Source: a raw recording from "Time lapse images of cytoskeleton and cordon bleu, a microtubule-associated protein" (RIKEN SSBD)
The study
The authors ask how microtubules affect condensate formation and actin assembly by the actin nucleator Cobl (cordon-bleu) at epithelial junctions. They use cell recordings and cell-free assays with purified proteins.

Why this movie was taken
It is the no-Cobl control in a set of cell-free TIRF assays for actin filament severing; the other recordings add 100, 200 or 400 nM Cobl, or 400 nM with microtubules. Grey shows filaments of rabbit skeletal muscle actin, 20% labelled with Alexa Fluor 488, polymerized at 0.5 µM in the chamber for 15 min and washed. At about the start of the recording the solution was replaced with buffer containing no Cobl, microtubules or added actin monomer. Inactivated (NEM) myosin on the glass tethers the filaments; 0.5% methylcellulose, room temperature. Single field, 82 µm wide, 0.16 µm per pixel; 91 frames about 10.3 s apart, 0 to 15.4 min. The paper describes 30 min of observation; whether this file is a part of it or was thinned in time is unknown. The images appear already background-subtracted and are lightly smoothed, with one fixed contrast and no bleach or drift correction, so dimming may be bleaching. TIRF shows only what lies close to the glass. Brightness cannot be compared between movies.

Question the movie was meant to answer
What happens to preformed actin filaments over time in buffer without Cobl?

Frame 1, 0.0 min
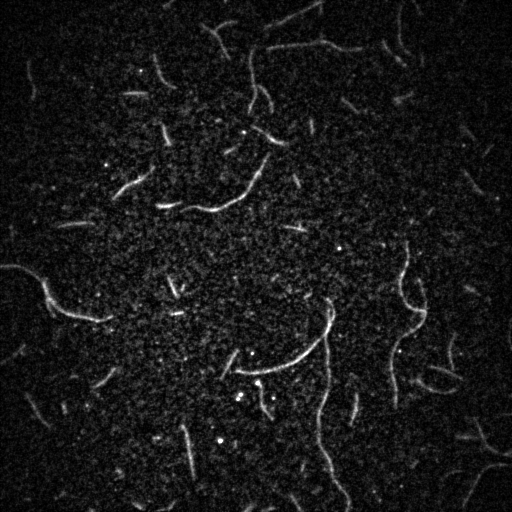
These are bare actin filaments, two-stranded helical polymers of ATP-binding subunits, held on glass by inactivated myosin that grips without pulling. While they grew, subunits joined mainly at the fast barbed ends. Subunits then hydrolyse ATP and slowly release phosphate, so after 15 min of assembly much of the lattice is probably ADP-actin, which dissociates more readily. With free monomer washed away, the ends should lose subunits without replacement. From other work, bare ADP barbed ends shorten by roughly 1 µm per minute and pointed ends far more slowly, though myosin tethers may slow this.

The experiment asks how much shortening and breakage happens without Cobl, the baseline for judging its severing. Severing would open a gap inside a filament and create new ends, whereas depolymerization would shorten it only from existing ends.

At the start the filaments are sparse and mostly continuous, from pieces a few micrometres long to one over 30 µm. Their smooth curves fit semiflexible polymers pinned at several points. Some run together along a brighter stretch and then diverge, as in the close-up, so they probably overlap or are bundled by methylcellulose crowding; such forks are not evidence of branching. One frame cannot show whether neighbouring pieces came from earlier breaks.

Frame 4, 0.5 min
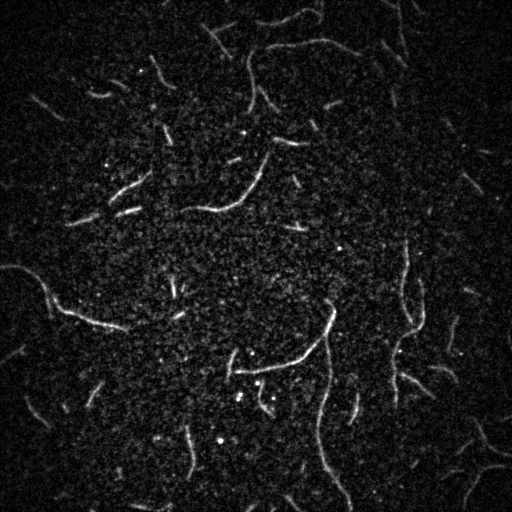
The filaments are mostly moving rather than losing mass: loosely tethered ones slide and bend while well-anchored ones hold their path. A short filament beside the left end of the long central curve slides roughly along its axis, about 6 µm in the first 20 s, then nearly stops. Another, near the curve's upper end, slides the opposite way, while fixed bright spots stay put, so stage drift or uniform flow cannot explain both. Thermal sliding is probable, since methylcellulose hinders sideways escape; a few still-active myosin heads are possible.

In the long filament at the left edge, the brighter stretch slides a few micrometres past its partner and a fork opens; in the close-up, two strands come together. Both support overlap or bundling over branching.

No clear severing appears: the short filament's departure widens a gap, but both pieces keep about their length. The predicted end loss, around 0.5 µm, is too small to judge yet.

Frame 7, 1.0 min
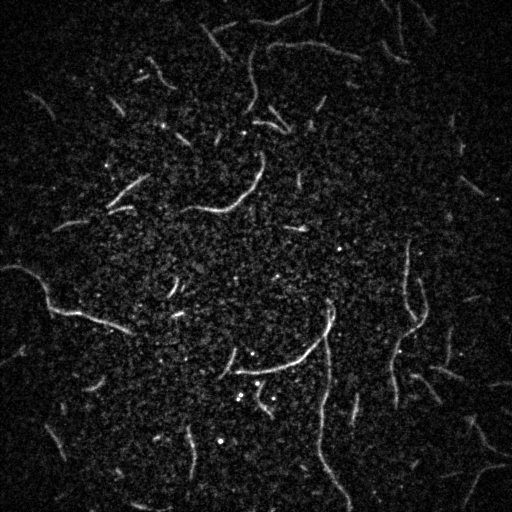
Weakly tethered filaments keep moving by what is probably thermal motion. The free upper end of the long central curve swings sideways and back between successive frames, while two filaments about 2–3 µm long to its upper left and above it turn through tens of degrees and wander. Such reversals fit Brownian motion near the glass better than steady pulling by residual active myosin. Longer filaments, with more myosin contacts, mostly keep their paths.

In the close-up, the bright upper stretch splits into two strands around a small gap, evidence that it is at least two overlapping filaments. The fork in the long filament at the left edge nearly closes, and one apparent side arm at right pulls away from an intact neighbour, so these were chance contacts. A new V above the central curve likewise forms when one filament slides about 3 µm to meet another.

I see no clear severing. The central curve and the trackable short filaments keep roughly their lengths, so end loss remains within measurement uncertainty.

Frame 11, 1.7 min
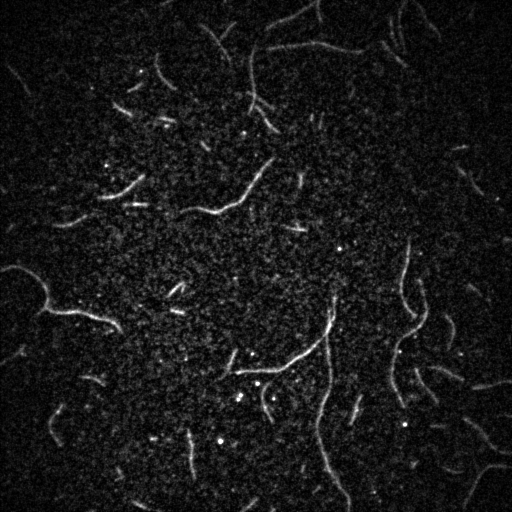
The filaments keep rearranging by sliding and pivoting, with no measurable loss of polymer. The central curve behaves like a tethered rod: its lower left part holds its path, probably where myosin grips it, while the free upper end swings right, bends nearly level and straightens again. It stays about 18 µm long, but the predicted loss this interval, under 1 µm, is near the measurement limit.

At the left edge, the brighter strand and its curved partner come fully apart by 1.2 min, so they were only in contact. The partner's thin free tip swings away, and by 1.7 min the strand's end touches the partner just short of that tip, making a fork again. The strand's far end retreats about 2 µm mostly because it curls over; this is not depolymerization.

The V above the central curve comes apart, and its filaments drift against the lower end of a longer one, making a new false branch. In the close-up, the small loop opens into two strands with separate tips, again fitting overlapping filaments. I see no clear severing.

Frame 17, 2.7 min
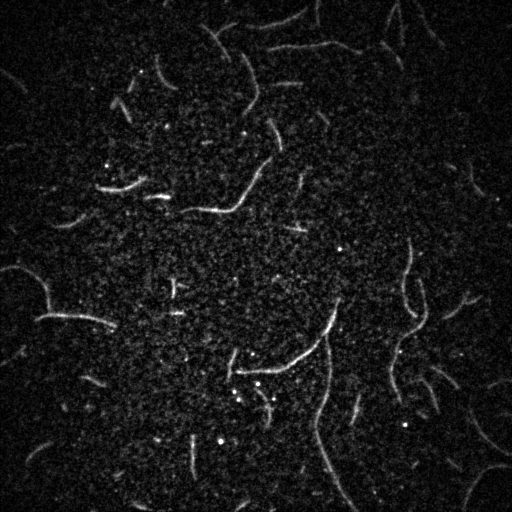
The polymer mostly rearranges, with little net loss so far. The central curve is still about 18 µm long, with both ends almost where they were, although its middle has bowed sideways and moved its bend. Unchecked barbed-end loss near 1 µm per minute should now be just noticeable, so this filament is probably shortening more slowly: myosin contacts, residual monomer or slowly dissociating ADP-Pi subunits at its end could each explain that.

Contacts keep opening and closing. The false branch above the curve breaks up, its long filament and two shorter pieces separating intact, the lower piece remaining about 5 µm long. In the close-up, the two separate tips merge into one bright strand, probably lying side by side again. The short filament beside the curve pivots back and forth, then slides about 3.5 µm toward it. At right, a free filament of 5–6 µm swings round until its end crosses another of about 3 µm; a tip juts out where they meet, so they overlap rather than join.

At the left edge, the brighter strand slides about 2 µm past its partner's end, and its tip emerges on the other side. I see no convincing severing.

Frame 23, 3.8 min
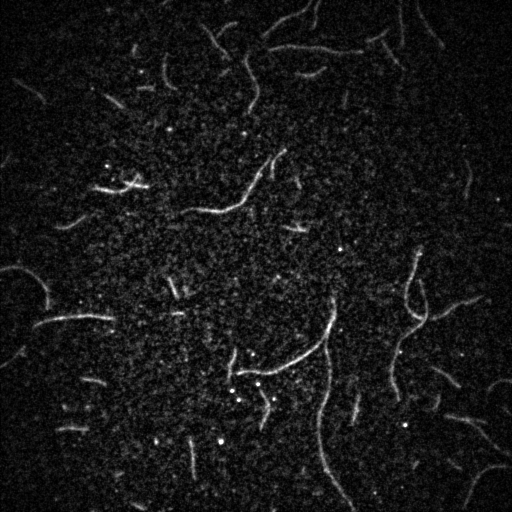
The filaments continue to join, slide and separate, with little net loss of polymer. The free filament about 5 µm long beyond the central curve's upper end moves onto it and at 3.1 min looks like a continuous extension. Within 10 s the two strands open around a small gap, then form a fork, so this was probably side-by-side overlap rather than end-to-end annealing or growth. At right, the two filaments that had just met line up in the same way and now look like one arm about 9 µm long, close to the sum of their lengths.

The short filament at the curve's other end touches it, then backs away along roughly its own axis and crosses the neighbouring filament, moving about 7 µm in 40 s and keeping its length near 4 µm. Such reversal supports thermal sliding, though occasional active myosin is not excluded. At the left edge, the curved filament and brighter strand now separate; the strand remains about 13 µm long, so this is lost contact rather than breakage.

The central curve still measures about 18 µm, so its ends shorten more slowly than 1 µm per minute. The roughly vertical filament near the bottom is different: its fixed lower end stays put while its upper end has receded, from about 8 µm at 1.7 min to 7 µm now, probably depolymerization from one end.

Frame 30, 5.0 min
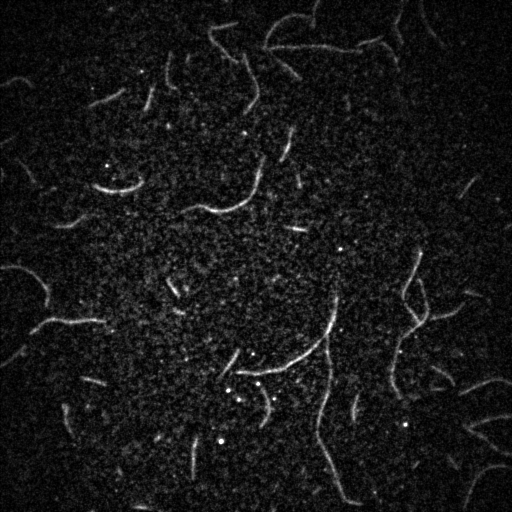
Most filaments keep rearranging, while one begins to depolymerize. At lower right, a filament held at its inner end had kept about 5.5 µm until roughly 4.6 min; its free end now starts to recede and it measures just under 5 µm. The free 5 µm filament leaves the central curve's upper end and pivots nearby, leaving the curve about 18 µm long, so they were only touching. The short filament crossing its neighbour first lies alongside it, then slides out past its left end and probably turns away, still near 4 µm, while the neighbour stays intact. Such mobile filaments have few lasting contacts, so myosin tethering alone is a weak explanation for slow end loss.

Near the top, another short filament swings against a long one's end, making a new false branch.

At right, the outer arm of the looped group suddenly looks broken, with a separate piece of about 3 µm beyond its tip. These are the two filaments that came together at about 2.4 min, now parting at about their original lengths, so this is lost contact and not severing. A gap in the loop's left arm closes again within 10 s, so that is no lasting break either.

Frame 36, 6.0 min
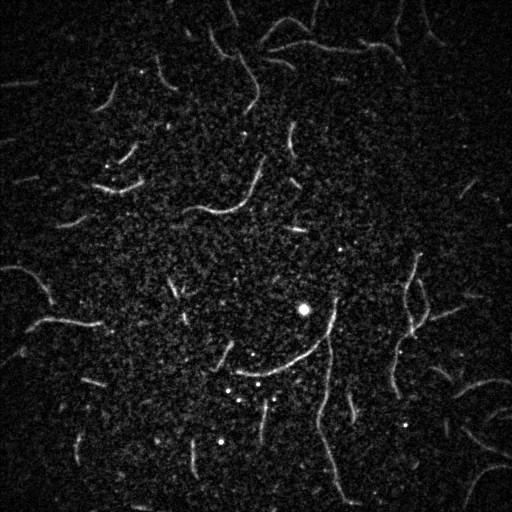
One filament now shortens steadily while others only bend and slide. The lower-right filament, still held at its inner end, shrinks from just under 5 to about 4 µm as its free end recedes, near the roughly 1 µm per minute known for ADP-actin barbed ends [PMC3181223]. Its neighbours do not: the central curve still measures about 18 µm, when at that rate it would have lost a third, and several free filaments of 4–5 µm persist. Nearly washed-out monomer would expose all ends alike, so the slow ones are probably held back individually. In other work single filaments also pause during depolymerization, at times that differ from filament to filament [PMC3181223].

A filament of about 5 µm, next to the left end of the long curve below the central one, hooks to a radius of roughly 1–1.5 µm by 5.8 min, then is nearly straight 10 s later at about the same length. Thermal forces can plausibly do this, as actin's persistence length is about 10 µm in other work, and the lattice survives it intact. Another short filament slides about 9 µm toward the central curve's left neighbour, curling on the way, and stays near 4 µm.

Near the top, three strands that met at one point come apart, again showing a false branch. At right the short arm and separate piece remain as two filaments. The bright spot that appears is probably a labelled aggregate.

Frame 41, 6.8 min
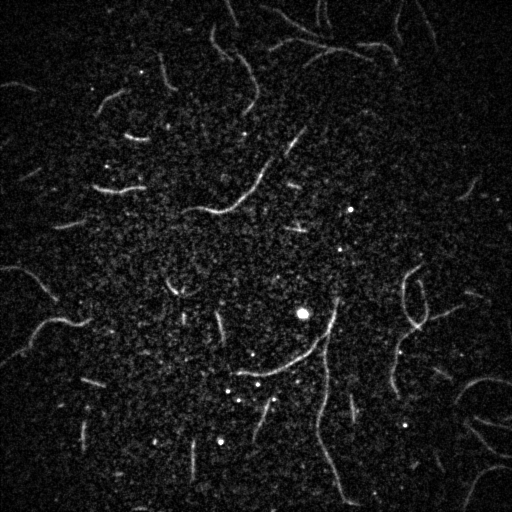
The filaments keep swapping partners, and the lower-right one continues to depolymerize from its free end, now little more than 3 µm long. The free filament near the central curve's upper end swings round until it points along the curve, about 2 µm from its tip. A single image would look like a severed filament, but the gap arises by approach: the free piece stays about 5 µm long and the curve about 18 µm. Near the top, a strand that looked continuous separates into two; a tip already jutting out where they overlapped favours lost contact over breakage. Conversely, the brighter strand at the left edge slides about 2 µm to meet the filament below it, resembling end-to-end joining.

The filament that had hooked beside the long lower curve bends again, then leaves intact, still about 5 µm long. Another short filament swings through tens of degrees and back about one fixed end, probably a single myosin contact.

I see no clear severing. Other short filaments persist, so end loss differs from filament to filament.

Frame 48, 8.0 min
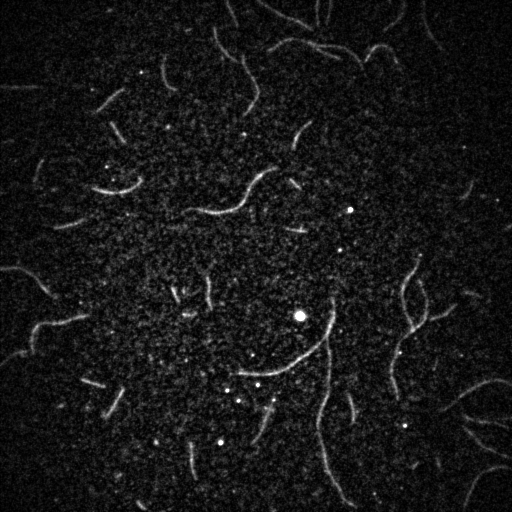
The lower-right filament loses about half its remaining length, falling from a little over 3 to about 1.5 µm, while most others still only pivot and slide by probable thermal motion. The central curve bends into an S as its upper end drops, yet remains about 18 µm long. Its free neighbour stays near 5 µm, and the gap between them widens to nearly 4 µm only because their tips move apart.

Below, a filament of about 2.5 µm swings roughly 160° around one end, as expected for a single myosin contact acting as a swivel. Beside it, a 5 µm filament slides about 7 µm toward the central curve, then slips back slightly. A nearby fragment under 2 µm turns but persists, so its ends are hardly losing subunits.

The two filaments touching at the left edge now meet at a sharp corner, which favours touching ends over annealing into one stiff polymer. By contrast, the overlap in the close-up endures: its free tip sways about 1 µm while the fork barely shifts, perhaps held by myosin or crowding. I see no severing.

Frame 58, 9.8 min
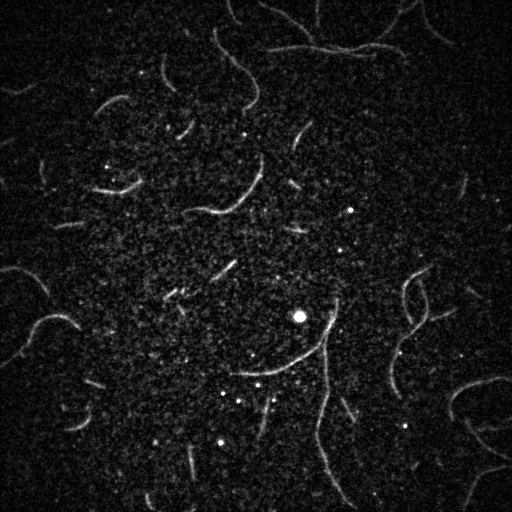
Depolymerization is uneven from filament to filament. The lower-right remnant has stopped shrinking at about 1.3 µm, and the filament near the bottom is down to about 6 µm, its upper end still receding slowly. At lower left, a filament that had kept close to 4 µm now measures about 3.5. The central curve first straightens toward its free neighbour, then swings upward without joining it and stays about 18 µm long, within measurement error.

Most filaments meanwhile bend, swivel and trade contacts, probably by thermal motion. A free filament of about 4 µm at upper left slides roughly 6 µm within about 20 s, then mostly pivots near its new position. At lower right, a longer filament's loose end curls into a hook while its lattice stays continuous.

Near the top, the two strands that had separated slide over each other until they overlap by several micrometres; a forked tip shows this is not a join. At the left edge, the sharp corner becomes a smooth curve, so annealing there is less easily excluded, though overlapping ends would look the same.

In the close-up, a second, shorter tip emerges beside the long one, showing again two filaments sharing only part of their length. I see no severing.

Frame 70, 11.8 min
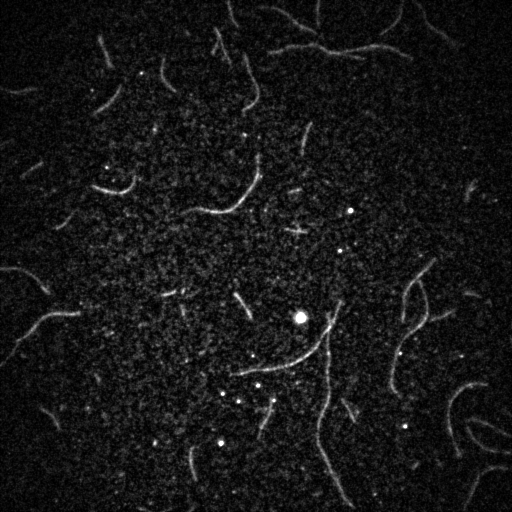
A filament now disappears completely. The lower-right remnant, about 1.3 µm long, is last visible at 11.0 min, ending a loss that was stepwise: steady near 5.5 µm, then about 1 µm per minute, then a halt near 1.3 µm. The final piece could have depolymerized or detached. At lower left, the filament that measured 3.5 µm shrinks to about 2 µm and begins to wander, and toward the left another, above the long left-edge one, falls from about 5 to 4 µm. The central curve flexes but stays about 18 µm long and its free neighbour about 5 µm. Below it, another 5 µm filament bends, then rotates and slides roughly 6 µm.

Near the top, the two overlapping strands shift along each other but stay crossed, one tip jutting out below the other. A filament of about 4 µm slides up some 14 µm to form another false branch. At the left edge, the strand and the filament below it part briefly at about 11.1 min with their tips side by side, making annealing there unlikely.

In the close-up, a tip now projects across the curve, so the two filaments cross rather than branch. The loop at right opens as its left arm detaches. I see no clear severing.

A 5 µm filament appears at upper left within about 20 s, probably drifting into the TIRF layer. Filament number is therefore a poor measure of severing or loss here.

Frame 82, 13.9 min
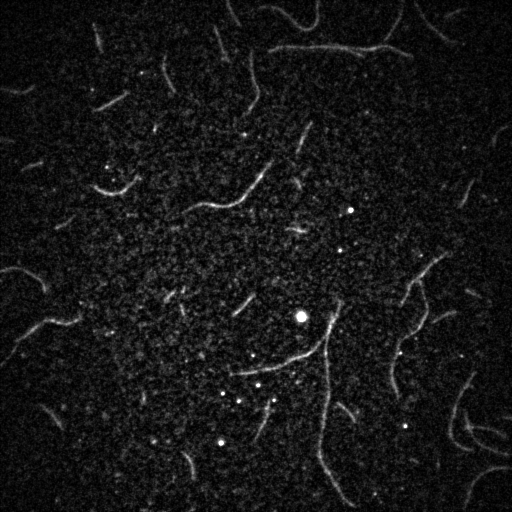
Most filaments still move by probable thermal motion, and end loss continues only in some. The central curve flexes but stays about 18 µm long, so net loss over nearly 14 min averages roughly 0.1 µm per minute or less, while the filament near the bottom is down to about 5 µm. In other work phosphate release has a half-time near 100 s [PMC3181223], so slow dissociation of ADP-Pi subunits no longer explains stable ends well. Residual monomer is also a weak explanation, because one filament in the same field shrank at about 1 µm per minute. Individually paused or blocked ends are likelier, but untested.

Below the curve, a filament of about 4.5 µm first bends, then swings roughly 80° within about a minute without shortening. A nearby piece of about 2 µm only turns.

In the close-up, the tip that crossed the long curve folds against it, making a brighter overlap 3–4 µm long. Near the top, two strands meeting at a corner now form a smooth U, which could be overlap or joining.

At right, the loop's left arm stays off the lower junction and slides upward across the other arm. Its short side arm stands off by a small gap, as expected for a filament that was free early on. I see no severing.

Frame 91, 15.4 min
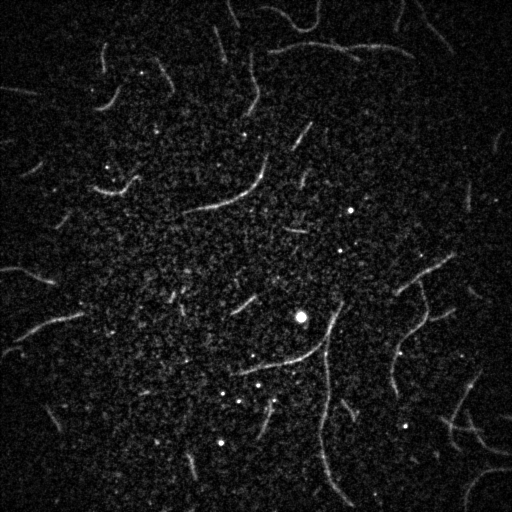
The filaments end as a mixed population: many are about as long as at the start, while some have shortened and one has vanished. The central curve remains about 18 µm long and its free neighbour about 5 µm, an end loss at or below about 0.1 µm per minute. The filament near the bottom has fallen to about 4.5 µm, roughly half its starting length, with its lower end still fixed, and the lower-left one is now a piece under 2 µm.

At the left edge, the brighter strand lies apart from the filament below it, their tips side by side, which again favours overlap over annealing. Below the central curve, two short pieces line up as one and separate again, so a gap alone does not mean severing. At right, the loop's left arm keeps sliding across the other arm, as a filament of its own.

Without Cobl, preformed actin therefore loses subunits from ends, unevenly and mostly slowly, over 15 minutes, and I find no break that lasts. Paused or blocked ends could explain the slow filaments, but neither is tested.

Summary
Each actin filament is a polymer held on the glass by inactivated myosin. Without added monomer, its ends can lose subunits, and severing would create new ends. From 0 to 15.4 min, loosely held filaments bent, pivoted and slid, probably by thermal motion, while tethered stretches kept their paths. Contacts formed and dissolved: apparent joining at 3.1 min opened within 10 s, and near the top two strands slid over each other and stayed crossed from about 9 min on.

The central curve stayed about 18 µm throughout, but other filaments shortened. A lower-right filament, held at its inner end, kept about 5.5 µm until 4.6 min, shrank at about 1 µm per minute to 1.5 µm by 8.2 min, halted near 1.3 µm, and was last seen at 11.0 min. The roughly vertical filament near the bottom kept its lower end fixed while its upper end receded, going from about 8 µm at 0.0 and 1.7 min to 6.5 at 6.0, 6 at 9.8 and 4.5 at 15.4. A filament toward the left, above the long left-edge one, fell from about 6 to 3.5 µm, and one at lower left from about 5 to under 2 µm, mostly after 9 min. These filaments were probably depolymerizing.

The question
Without Cobl, most filaments survive for 15.4 min and move, while some lose subunits from an end, at rates from about 0.2 µm per minute up to the roughly 1 µm per minute known for ADP-actin barbed ends [PMC3181223]. I saw no lasting break. The apparent break at right at 5.0 min was two filaments that had come together at about 2.4 min and then parted. The 400 nM Cobl recording, by contrast, shows small gaps opening inside filaments that keep their positions. Its filaments hardly move, however, so tethering may differ between the two fields. Ten-second sampling, dimming and a single field limit the answer, and filament counts do not settle it, since filaments enter and leave the TIRF layer.

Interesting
1. Shortening differs between filaments and starts and stops: the lower-right one was steady, then shrank fast, then halted, while the central curve barely changed. Residual monomer in the shared buffer cannot easily explain this, so individually paused or blocked ends are likelier. In other work an increasing number of filaments pause over about 10 min [PMC3181223]. I am confident of the difference, but not of the cause; myosin contact, capping or labelling damage are open. Polarity-marked filaments, with varied illumination or tether density, would test this.

2. The overlap in the close-up lasts all 15 min, although its tips and fork shift, while most other contacts dissolve. Crowding by methylcellulose or shared myosin tethers could stabilise it. I am confident it persists and unsure why. Two-colour filaments with varied methylcellulose and myosin would help.

3. A filament of about 5 µm hooks to a radius of 1–1.5 µm at 5.8 min, then straightens without visible breakage. Thermal bending alone may rarely sever bare actin here. My confidence is moderate, from one clear case. Faster imaging of many bends, with and without Cobl, could relate curvature to breakage.

